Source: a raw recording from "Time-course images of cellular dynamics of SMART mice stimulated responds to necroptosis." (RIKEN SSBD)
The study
Primary peritoneal macrophages and embryonic fibroblasts from transgenic mice expressing SMART, an ECFP/Ypet FRET sensor built on an MLKL fragment, are imaged untreated or with cell-death stimuli, some with the RIPK3 inhibitor GSK'872 or on Ripk3 or Mlkl knockout backgrounds.

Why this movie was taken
It is the TNF + BV6 + zVAD condition in wild-type fibroblasts; related clips are untreated or also given GSK'872. Cells were primed with IFN-beta (inferred), then given 10 ng/mL TNF, 0.5 uM BV6 (IAP inhibitor) and 20 uM zVAD (caspase inhibitor); when, relative to this clip, is unknown. Left: summed CFP + FRET fluorescence. Right: same cells, hue is FRET/CFP ratio relative to the median of bright pixels in the first two frames (blue 0.8 or less, cyan 0.95, green 1.1, yellow 1.25, red 1.4 or more); the ratio is designed to rise with RIPK3-MLKL activation. Pixels too dim for a ratio are grey; hue is unreliable in dim areas and at moving edges, and bleaching is uncorrected. Widefield, 60x oil, 37 C, small crop enlarged to 0.107 um/pixel (each panel about 64 um wide). 10 frames, 0 to 45 min at a listed 5 min interval, excerpted from 60 frames; the clip's place in the full recording is unknown.

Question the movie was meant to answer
Does the FRET/CFP ratio or the appearance of these cells change over time under this treatment, and if so, when and where?

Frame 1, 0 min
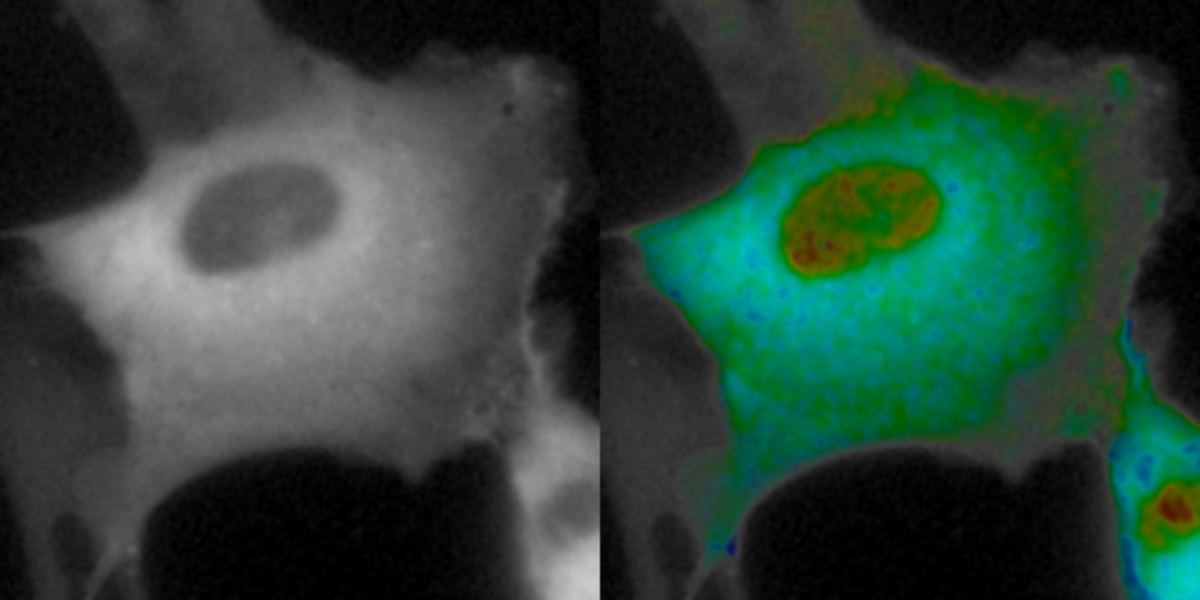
This embryonic fibroblast carries SMART, a sensor built on a fragment of MLKL, the executioner of necroptosis. Normally, TNF bound to its receptor recruits RIPK1, cIAP ubiquitin ligases hold RIPK1 in a pro-survival complex, and caspase-8 restrains any death signal that escapes. BV6 removes the cIAPs and zVAD blocks the caspases, so RIPK1 can engage RIPK3. RIPK3 then phosphorylates MLKL, which oligomerizes and permeabilizes the plasma membrane. Interferon priming, if used, probably raised MLKL levels. The experiment asks whether the sensor's FRET/CFP ratio rises as this pathway fires, and how that relates to the cell's collapse.

For now the cell looks alive and intact. It is broadly spread and anchored by tapered corners, with a smooth oval nucleus and a thin, ruffled lamella on one side. Its cytoplasm retains the sensor, and the ratio there is near or slightly below the reference, giving no clear sign of RIPK3-MLKL activation. The nucleus holds less sensor and reads higher, as does the nucleus of the brighter neighbour. That shared pattern is probably a baseline difference between compartments, or background bias where signal is weak, so later changes should be judged within each compartment. Upstream signalling could already be under way unseen.

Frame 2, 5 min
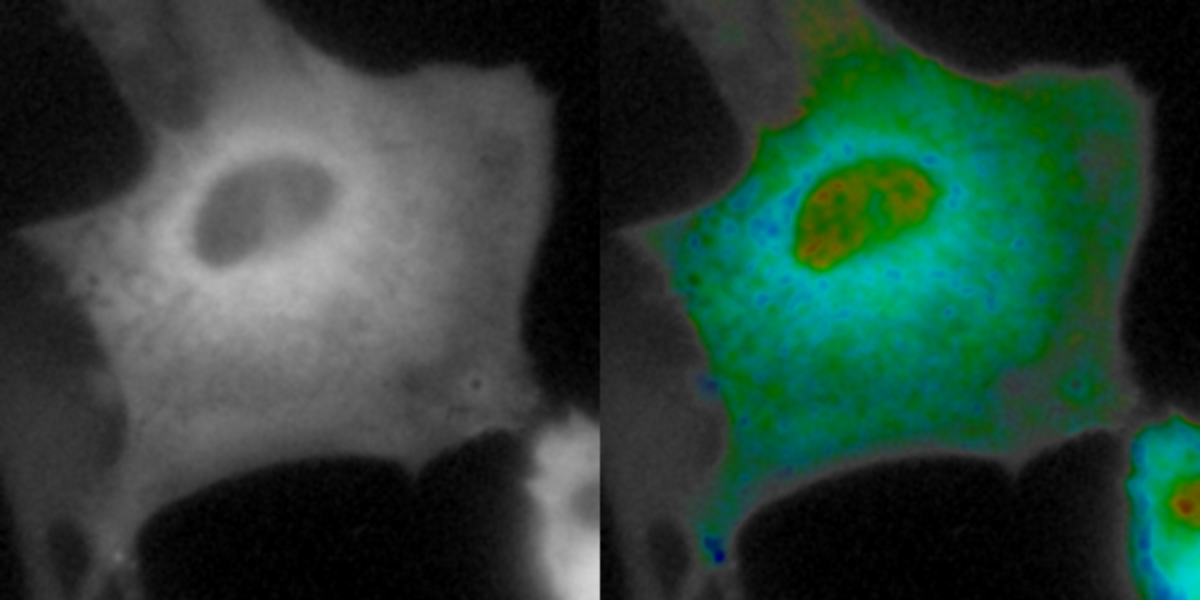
The fibroblast stops ruffling and its cytoplasm changes texture, but the sensor gives no convincing sign of RIPK3-MLKL activation yet. The thin, ruffled lamella has given way to a smoother, concave edge between anchored corners, which suggests that local actin-driven protrusion has stopped while adhesions still hold. The cytoplasm is now mottled with small sensor-poor spots, most clearly near the tapered corner beside the nucleus. These are probably organelles or vesicles that exclude the sensor, perhaps starting to swell, though a small focus shift could also reveal them. The nucleus looks slightly smaller, which is open to the same doubt.

The neighbour has withdrawn the thin process that lay along this cell and become more compact. That could be early rounding or ordinary motility.

Cytoplasmic FRET/CFP stays near its starting range, with patchy shifts in both directions, and the nucleus reads the same or slightly lower. Both cells retain the sensor, so there is no sign of gross membrane rupture.

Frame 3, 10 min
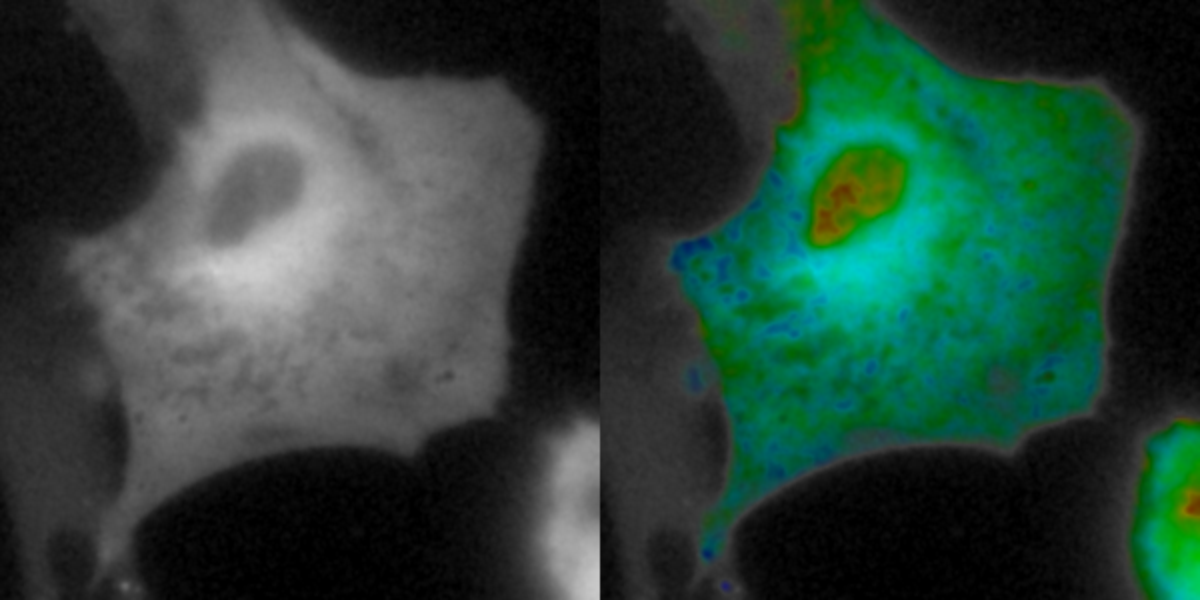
The fibroblast begins to contract, yet its cytoplasmic SMART ratio still shows no sustained rise. Its left corner has pulled inward and its free edge has become straighter and more angular. Sensor signal has strengthened beside the nucleus and in the once-thin periphery, as expected if the cell body is thickening. The nucleus is now clearly smaller, narrower and turned, so the shrinkage suspected at 5 min is probably real. Lower spreading tension would let it flatten less, though water loss or condensation could also contribute. The sensor-poor spots have grown into irregular, elongated patches, which fits swelling or clustering organelles better than focus alone.

The compact neighbour has lost its ragged margin, and its cytoplasmic ratio has moved from below the reference to slightly above it. This could be early RIPK3-MLKL activation, but rounding and defocus make one frame insufficient. Both cells retain sensor, so there is no sign of gross membrane rupture.

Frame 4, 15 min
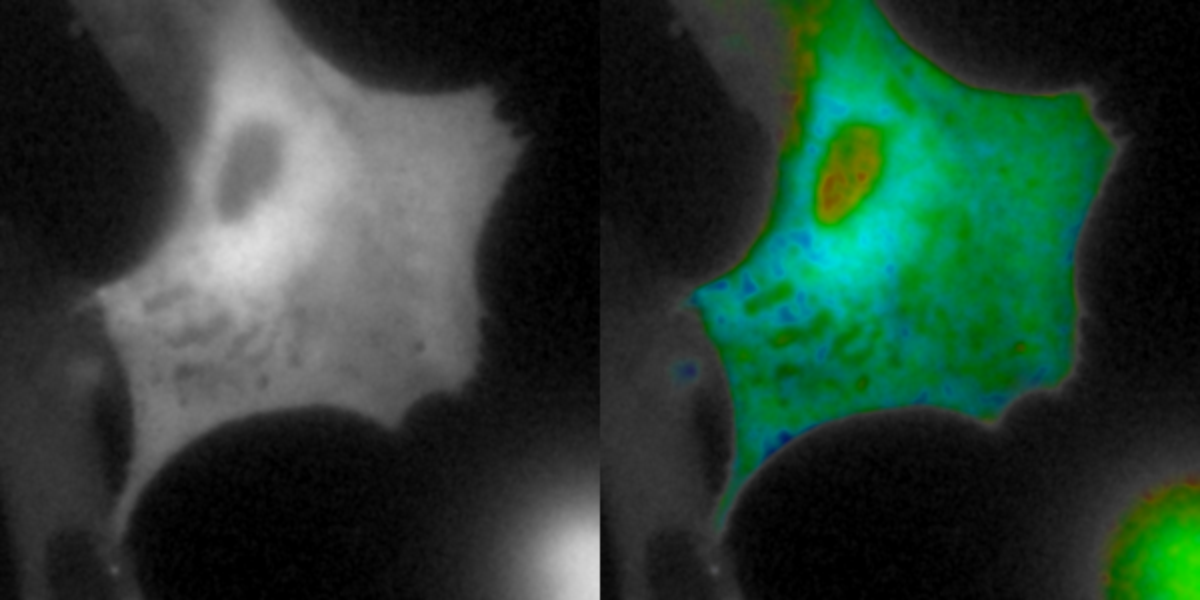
The fibroblast keeps contracting, still without a sustained rise in its cytoplasmic SMART ratio. Its free edge has bowed inward between anchored corners, and short spikes at the upper corner are probably retraction fibres left where adhesions hold. This pattern fits cortical tension outpacing protrusion, although contraction alone does not identify necroptosis. The nucleus has narrowed and shrunk again, while sensor signal around it has broadened, consistent with a thickening cell body. The sensor-poor patches are now larger and more distinct, so organelle swelling or clustering looks more likely. Their slightly higher ratio than the surrounding cytoplasm is probably weak-signal bias.

The neighbour has become a smooth, bright, rounded body, largely out of focus. Its ratio is now more uniformly above the reference, strengthening the case for RIPK3-MLKL activation there, but blur mixes nuclear and cytoplasmic signal. Its retained sensor argues against gross membrane rupture so far.

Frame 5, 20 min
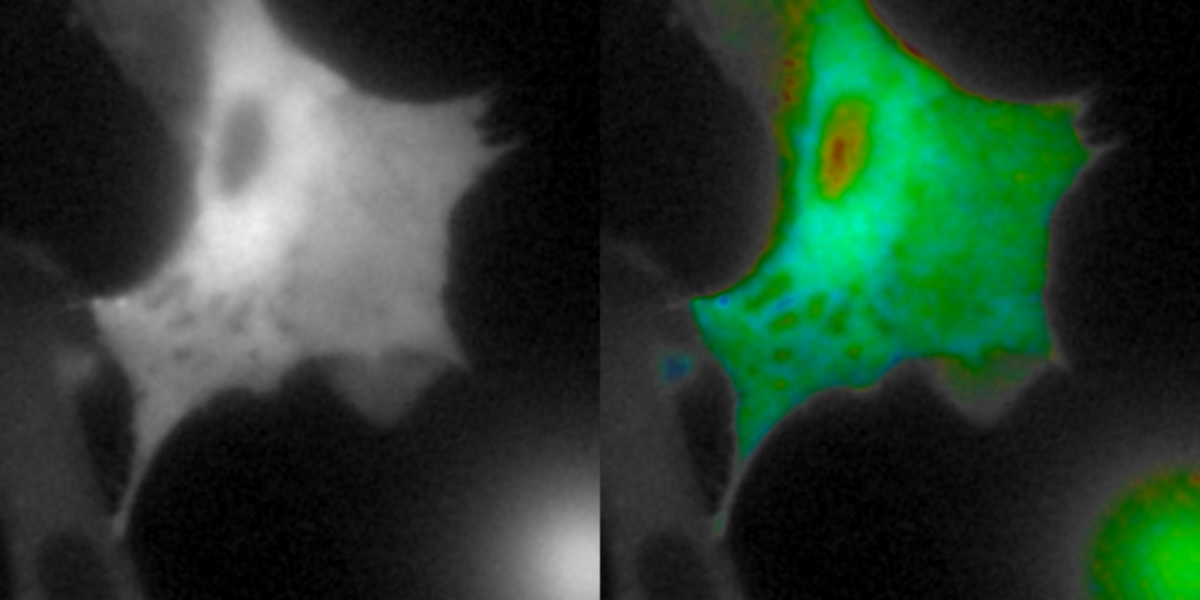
The fibroblast now shows the first broad rise in its cytoplasmic SMART ratio, which could mark the onset of RIPK3-MLKL activation. Both the perinuclear cytoplasm and the periphery have moved from near or below the reference to modestly above it. The rise includes the bright, thick region beside the nucleus, so weak-signal bias is unlikely to explain it, although it needs to persist. The nucleus stays high without a matching clear increase.

Contraction continues: the free edge bows further inward, and the upper corner frays into longer probable retraction fibres. Along the lower margin, thick cytoplasm has withdrawn and a thin sheet reaches about where the old corner stood. It is probably a thinned, still-attached remnant, though brief lamellar protrusion is possible. The nucleus has narrowed again, and the elongated sensor-poor patches have become smaller and rounder, which weakens the idea of steady organelle swelling.

The rounded neighbour remains above the reference without a clear further rise. Both cells retain sensor, so neither shows gross rupture.

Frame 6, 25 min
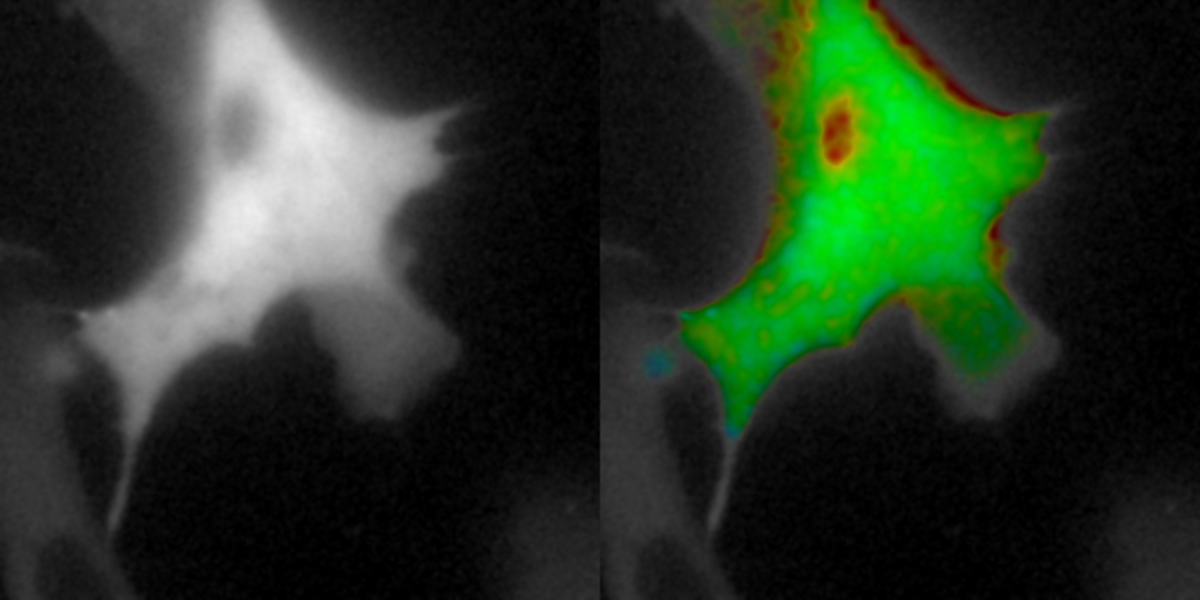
The fibroblast's cytoplasmic SMART ratio rises again and more evenly, so the increase at 20 min has persisted. The thick, bright cytoplasm beside the nucleus now shares it, making RIPK3-MLKL activation more likely, although cell thickening and blur could still bias the ratio.

The neighbour has abruptly lost almost all its signal, leaving a faint diffuse glow where the bright rounded body was. Sudden escape of soluble sensor through a ruptured membrane would fit necroptosis, especially after its earlier ratio rise, but a rounded cell could also have detached and drifted away.

The fibroblast contracts sharply between its remaining attachments: its free edge is deeply notched, its lower corner has drawn into a thread, and its body is brighter, as expected from thickening. The body has withdrawn from the thin sheet while the sheet's tip barely moved, favouring an attached remnant over protrusion. The sensor-poor patches have faded, perhaps hidden by thicker or defocused cytoplasm. Its retained sensor argues against gross rupture.

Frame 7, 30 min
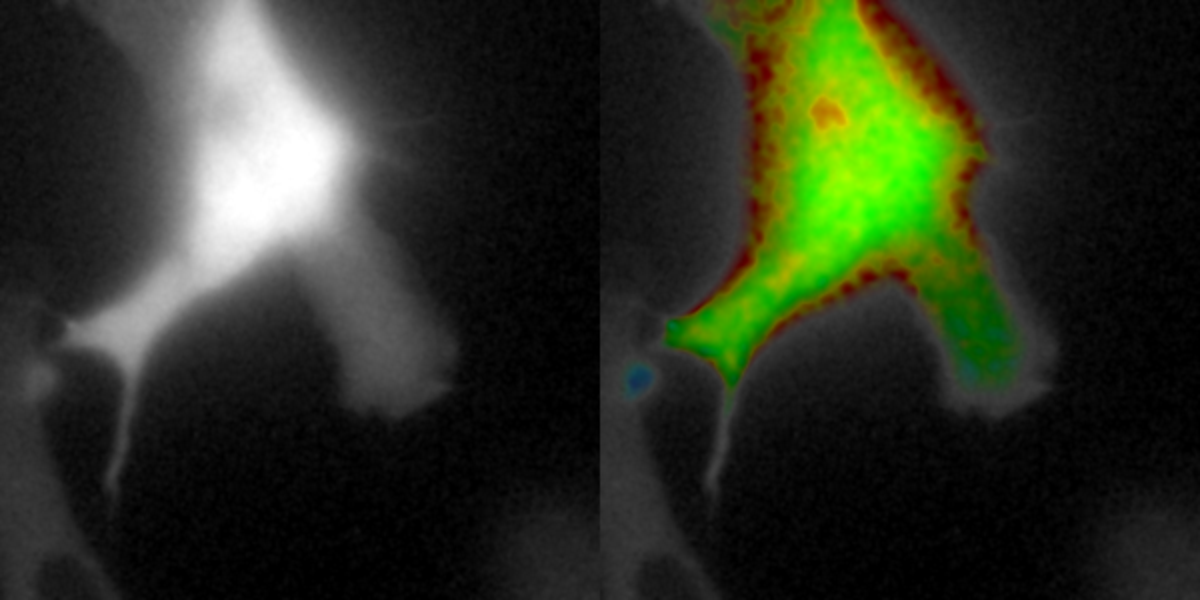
The fibroblast's SMART ratio rises for a third interval as the cell pulls into a compact body, strengthening the case for RIPK3-MLKL activation. The increase extends through the thick central cytoplasm, where signal is strongest; the very high rim is probably a blurred or moving-edge artefact. The nucleus is smaller, less distinct and closer to the cytoplasmic ratio, probably because thickened cytoplasm now overlaps it in the blur.

The upper corner has released and retracted, leaving faint fibres, and the lower thread has shortened to a small knob, so adhesions are giving way under tension. The thin sheet has lengthened and narrowed as the body withdrew from its nearly stationary tip, further supporting an attached remnant. Its ratio stays lower, but weak signal makes that comparison unreliable.

The body has brightened, as expected from thickening, with no sign of gross sensor leakage. The neighbour's faint glow persists in place, which makes simple drifting away less likely but does not prove rupture.

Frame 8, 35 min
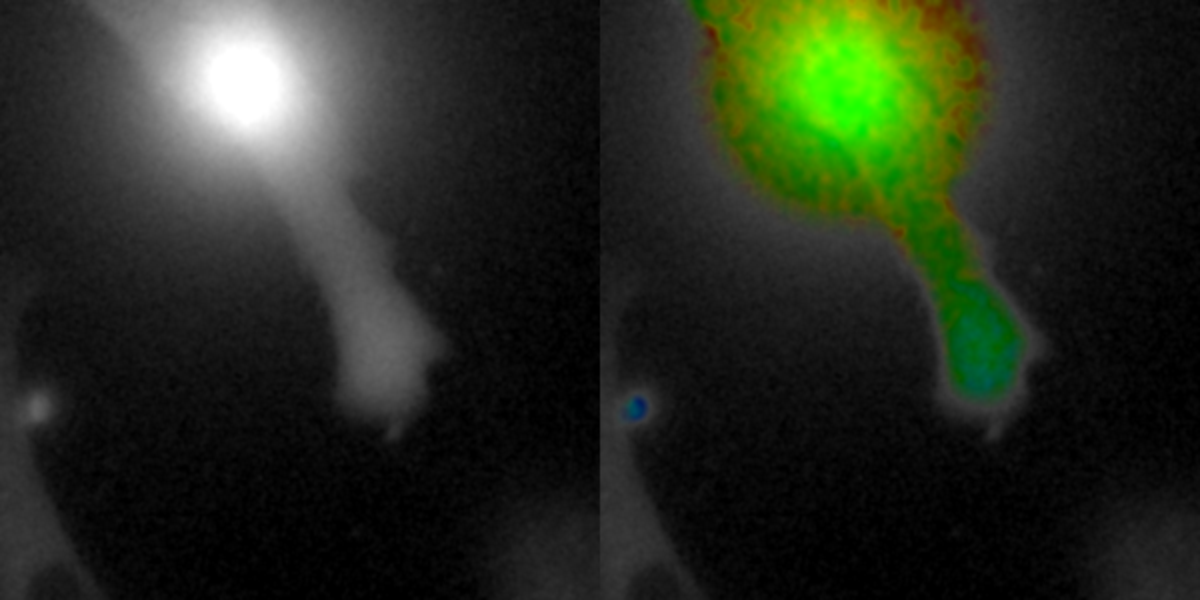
The fibroblast rounds up within this interval, while its SMART ratio stays above the reference but no longer clearly climbs. Its opposite arm, with the forked end and trailing thread, has let go and retracted completely, so the last strong anchors on that side have failed under cortical tension. The body is now a compact, very bright ball, probably lifted out of the focal plane, as its broad halo suggests. The thin sheet has become a narrow stalk with a blunt, spiky end, apparently still tethering the body to the substrate.

The ball's core reads slightly lower than the cytoplasm did at 30 min, but defocus now mixes compartments, so this could be a plateau rather than a fall in RIPK3-MLKL activation. The stalk's end still reads lower than the body.

The concentrated signal argues against gross membrane rupture. The cell now resembles the neighbour in its rounded stage, before its signal vanished, suggesting a shared sequence.

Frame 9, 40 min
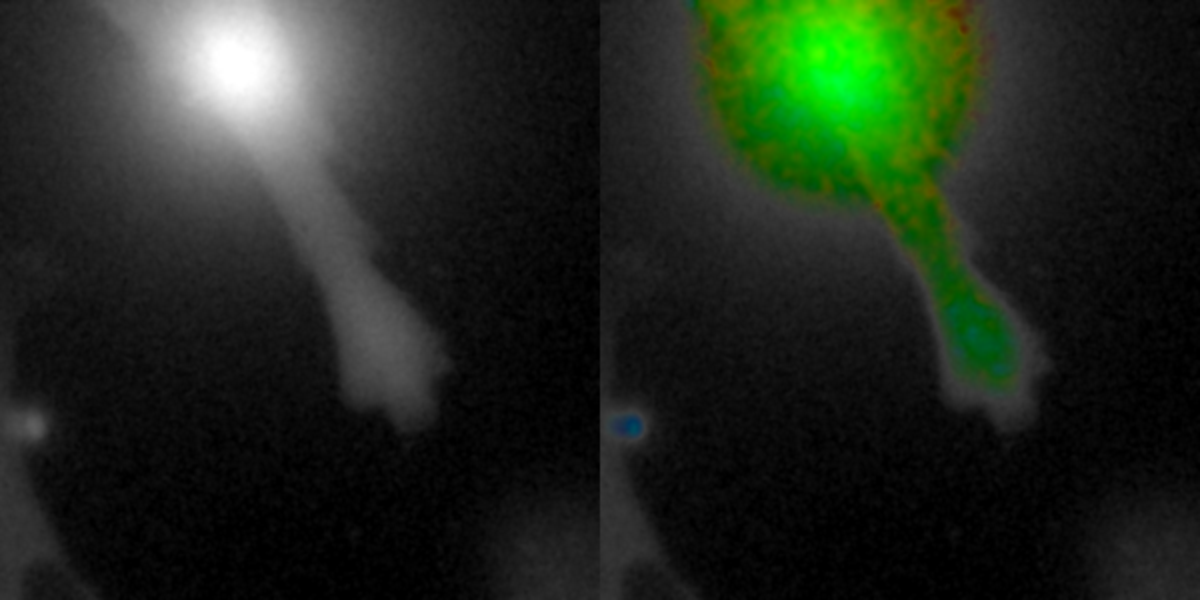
The fibroblast holds its rounded state, with one stalk still in view, while its SMART ratio drifts slightly down. The body and its rim both read a few per cent lower than at 35 min but remain above the reference, so RIPK3-MLKL signalling may have stopped increasing. Defocus could produce the same small decline.

Tension has eased to a slow pull: the body has shifted 2 to 3 um further from the stalk's foot, and the stalk has thinned, but the foot has held. The foot's fine spike has become short, blunt lobes, perhaps small blebs or residual protrusion, so this end may not be an entirely passive remnant. Its lower ratio is still hard to trust at such weak signal.

The body's core has dimmed a little, but its light summed over the broad halo has not fallen, so the cell has probably lifted further out of focus rather than leaked sensor. A dim, spread neighbour that lay beside the fibroblast's released arm draws its margin back, yet keeps its sensor. The collapsed neighbour's faint glow persists.

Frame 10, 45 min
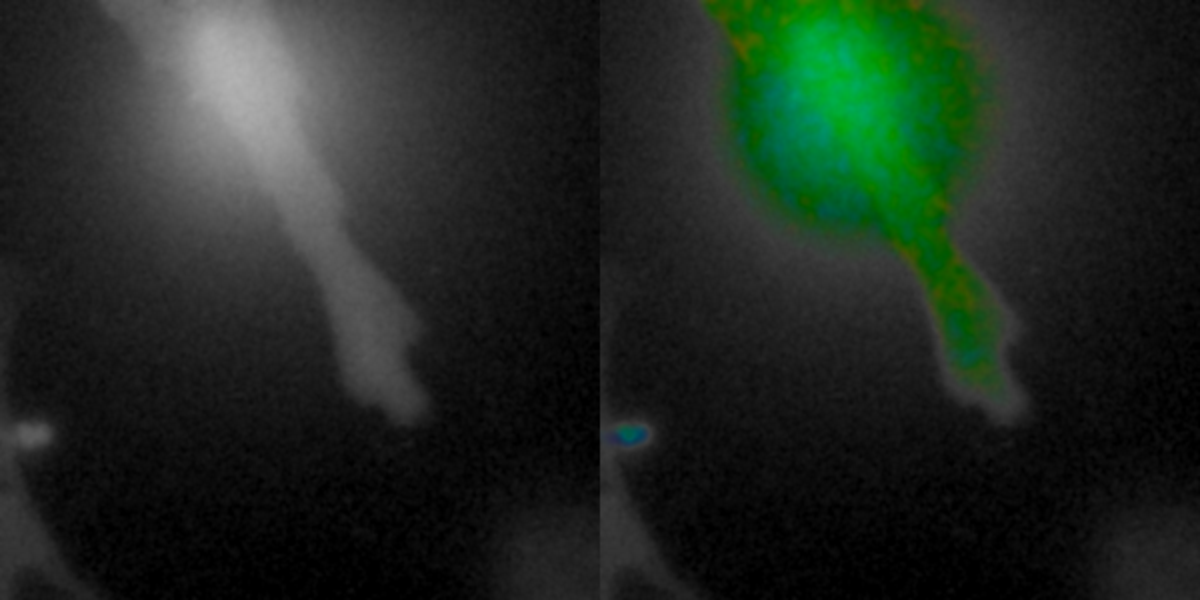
The fibroblast's SMART ratio falls clearly back toward the reference, to about 5% above it, as its rounded body moves further out of focus. The core is much dimmer, but the halo has broadened and the body's total light is nearly unchanged. That argues against substantial sensor leakage: the cell has probably lifted higher while keeping its cytosol, so its membrane shows no sign of gross rupture.

The fall could mean less active RIPK3-MLKL, but defocus may also lower the measured ratio. Bleaching is a poor explanation, because the stalk's foot does not fall with the body; it reads slightly higher than at 40 min and now exceeds it.

The stalk's foot narrows and its lobes shrink while its tip holds. As the body blurs, a sharp band remains in focus beneath it, running from the foot toward a dim neighbour on the opposite side. That neighbour has lain partly under the fibroblast since the start. The stalk is probably the fibroblast's stretched remnant, because its tip sits where the cell's corner was anchored, but it could include a process of that neighbour.

The other neighbour's faint glow persists. Only that cell shows near-total signal loss, and this fibroblast's death remains unproven.

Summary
TNF activates RIPK1 through its receptor; BV6 removes the cIAPs that restrain it, and zVAD blocks caspase-8. RIPK1 can then engage RIPK3, which phosphorylates MLKL to permeabilize the plasma membrane. The SMART sensor, built on an MLKL fragment, reports MLKL oligomers reaching the membrane in cell lines (PMC6203740).

At 0 min the fibroblast is spread, with cytoplasmic ratio near or slightly below the reference. By 5 min it stops ruffling, and from 10 min it contracts as its nucleus shrinks, from about 150 to 40 um2 in projection by 20 min, and sensor-poor patches spread through the cytoplasm. Its ratio rises broadly from 20 to 30 min while its anchors give way. It becomes a bright, rounded body with one stalk at 35 min, when the ratio levels off. The ratio drifts down at 40 min and falls at 45 min as the body goes further out of focus, with its total light nearly unchanged.

The neighbour is ahead: it compacts by 5 min, its ratio rises by 10 to 15 min, and nearly 90% of its signal is gone by 25 min. That fits membrane rupture, but detachment remains possible.

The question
Yes for change, only partly for cause. Fibroblast shape changes from 5 to 10 min, before its cytoplasmic ratio rises at 20 min; the rise strengthens through 30 min, including in thick, bright cytoplasm, where it reaches about 1.16 from 0.97, then levels off at 35 min and partly reverses by 45 min. The neighbour's ratio rises at 10 to 15 min, before its signal loss at 25 min.

The 20 to 30 min frames are the best evidence for RIPK3-MLKL activation. In companion clips, bright cytoplasm of untreated fibroblasts stays within about 3% over 45 min. A fibroblast given the same stimuli plus GSK'872 rounds up and divides, and its ratio rises only from about 0.94 to 1.00. Rounding and blur can therefore raise the reading, but in that cell by only about a third of the rise seen here. One dividing cell is a limited control, and neither necroptosis nor the fibroblast's death is proven.

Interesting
1. Fibroblast contraction begins about 10 min before its broad ratio rise. Detachment might be driven upstream of MLKL, or the sensor might lag or miss weak early activation. The order is fairly clear in this one cell; its cause is uncertain. Imaging Mlkl-knockout and GSK'872-treated cells with faster sampling and a myosin inhibitor would separate these.

2. Sensor-poor patches appear at 5 min, enlarge by 15 min, then shrink and fade by 25 min while the nucleus narrows. This could be transient organelle swelling with water loss or tension release. Confidence is moderate for the patches, low for their identity, because thickening could hide them. Confocal stacks with mitochondrial, ER and lysosomal markers would test it.

3. The neighbour loses its signal 10 to 15 min after its ratio first rises, whereas the fibroblast retains sensor 25 min after its own. In L929 cells, HMGB1 escapes about 44 min after the rise on average, and losing the ESCRT-III protein CHMP4B shortens the time from HMGB1 release to bursting (PMC6203740), so membrane repair or MLKL dose might set this delay. Confidence is low with two cells. Adding a membrane-impermeant dye and perturbing ESCRT-III would test it.

